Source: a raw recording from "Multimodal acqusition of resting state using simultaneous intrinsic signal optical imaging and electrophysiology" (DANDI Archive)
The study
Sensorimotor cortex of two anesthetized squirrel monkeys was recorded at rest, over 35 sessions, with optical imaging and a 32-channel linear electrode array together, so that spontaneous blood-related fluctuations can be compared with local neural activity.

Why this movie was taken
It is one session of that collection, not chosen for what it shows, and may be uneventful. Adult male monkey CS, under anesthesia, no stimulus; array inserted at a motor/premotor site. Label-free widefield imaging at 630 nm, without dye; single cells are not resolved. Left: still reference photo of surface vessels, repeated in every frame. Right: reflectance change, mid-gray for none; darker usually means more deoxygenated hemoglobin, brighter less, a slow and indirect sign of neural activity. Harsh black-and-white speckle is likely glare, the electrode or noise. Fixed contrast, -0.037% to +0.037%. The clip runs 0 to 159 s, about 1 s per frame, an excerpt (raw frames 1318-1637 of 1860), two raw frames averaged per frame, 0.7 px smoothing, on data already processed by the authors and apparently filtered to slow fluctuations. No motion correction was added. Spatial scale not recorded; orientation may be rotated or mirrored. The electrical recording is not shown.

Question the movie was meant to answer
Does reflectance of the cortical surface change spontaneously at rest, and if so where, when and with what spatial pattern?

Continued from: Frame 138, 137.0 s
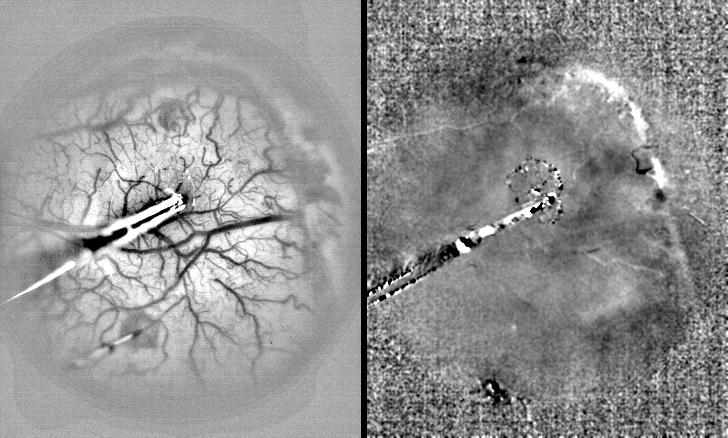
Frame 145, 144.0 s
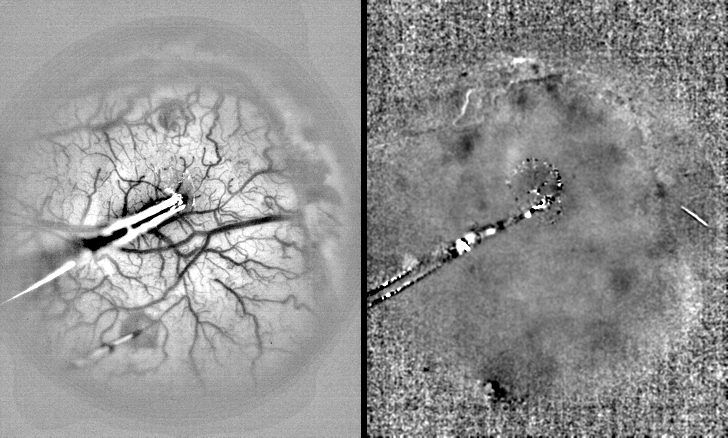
The cortex again trades its oxygen-poor beds, and among the vessel branches oversupply gives way to relative deoxygenation. The pale domain there drains by about 140 to 142 s, and a compact dark patch replaces part of it by 143 to 144 s. Arteriolar tone returning after dilation could let deoxygenated hemoglobin build up, though filtering may exaggerate this reversal, as at 89 s.

The bed between the array tip and outer large vessel stays strongly dark to about 140 s, then fades in place. On the array's other side, a compact patch darkens from 140 s, is clearest around 142 to 143 s and persists, with slightly paler tissue toward the tip. Local vasomotion or neural fluctuation would both suit this staggered timing.

The bright arc and dark loop dissolve by 144 s, probably as edge movement or fluid settles, yet the line outside the cortex stays bright, so one simple displacement does not explain every sharp feature. The fine branch across the large vessel fades with the arc. A short pial segment near the new patch brightens from 139 to 140 s, perhaps through narrowing or better-oxygenated blood.

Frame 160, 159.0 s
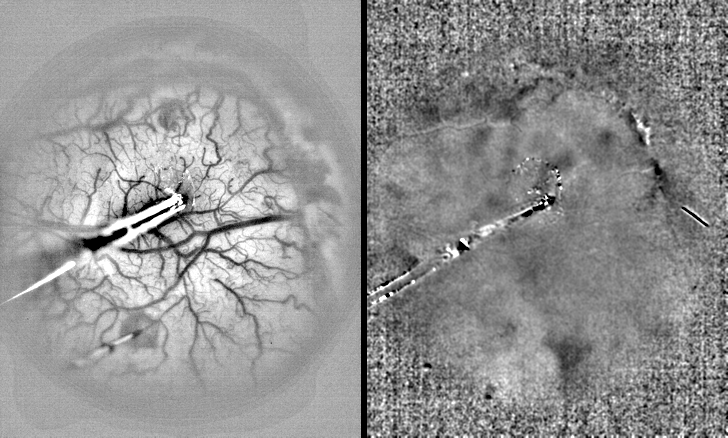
The cortex ends the clip by evening out several beds and then opening a new oxygen contrast elsewhere. Beyond the array tip, a dark band deepens to about 149 s beside a pale domain nearer the tip, then the band drains by 154 to 156 s and the pale domain weakens. A weaker dark patch toward the outer large vessel at 156 s shrinks to a small spot. Across the large vessel, the compact patch fades by 152 s, and by 159 s a distinct oxygen-poor patch borders a broad pale domain near the far margin. They meet along the same fixed border as at 4, 22, 38 and 81 s, with the array-base side now oxygen-rich, as at 4 s. Neighbouring beds with opposite flow changes would fit, whether vasomotion or neural activity drives them.

The bright marginal arc at 152 to 156 s adjoins sharp edges while the outside line turns dark, so movement or fluid probably contributes. Thin pial lines brighten then too, leaving vessel change uncertain.

Over the clip, resting reflectance does drift, mostly as local patches lasting several seconds, often out of step and sometimes sharing this one boundary. Their neural origin cannot be judged without the electrical recording.

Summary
Cortical neurons and glia consume oxygen while pial arterioles set local inflow. Deoxygenated hemoglobin therefore reflects both use and supply, and it darkens tissue at 630 nm. In this anesthetized monkey, that balance drifts without a stimulus. The initial patches fade in place by about 10 s. Deoxygenated domains then appear and drain at different times on either side of the large vessel. Relatively oxygen-rich tissue develops among its branches by 34 s and borders darker tissue through 41 s. From 76 to 83 s, vessel relief and changing margins indicate a probable displacement of brain or camera, with the clip's largest whole-window darkening, about 0.0055%. By 89 s the tissue pattern is nearly inverted, partly a filter rebound, and it recovers by 95 s. Several beds even out by 105 s before local contrasts return, and a new dark patch borders paler tissue at 159 s. Vasomotion, neural fluctuation and systemic rhythms remain possible drives.

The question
The movie answers this partly. Reflectance does change at rest, by hundredths of a percent, mainly as broad, soft-edged patches that last several seconds and usually do not trace surface vessels. Little of the variation, about 6%, is shared by the whole window, and most of that comes from the 79 s event. Patches recur among the large vessel's branches, beyond the array tip and along the margin, often out of step. Patchiness suits vasomotion, which is patchy and intermittent in awake mice (PMC12361817), but does not exclude local neural drive. Most patches fade in place; a shift from 46 to 55 s might be spread. Tempo cannot be trusted: noise outside the cortex occupies the same band, roughly 0.01 to 0.08 Hz, so filtering alone makes signals alternate over about 8 s. Neural origin cannot be judged here.

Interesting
First, one border across the large vessel returns at 4, 22, 38, 81 and 159 s in nearly the same place, with the array-base side pale, dark, dark, dark and pale. It runs beside surface branches without following one. It might be a watershed between vascular beds, an areal boundary, or an overlying membrane edge. I am confident of the pattern, not the cause. Speckle flow imaging and a motor or somatosensory map of the same window would separate these.

Second, a marginal territory on the branching-vessel side darkens near 28, 96 and 130 s, and tissue at the large vessel's outer end near 46 and 122 s. Each may have its own vasomotor rhythm, but I have low confidence, given few, irregular events beside glare. Longer, motion-corrected recordings with arteriolar diameter would test recurrence.

Third, a winding pial branch across the large vessel is dark at 24 and 98 s and bright at 46, 122 and 140 s. At 46 s the change is centred on the vessel, and it stays bright after the line outside the cortex flips near 52 s. Its diameter or blood oxygenation may change; confidence is low because it partly follows that line overall. Tracking its edges at an oxygen-insensitive wavelength, alongside respiration and blood pressure, would help.

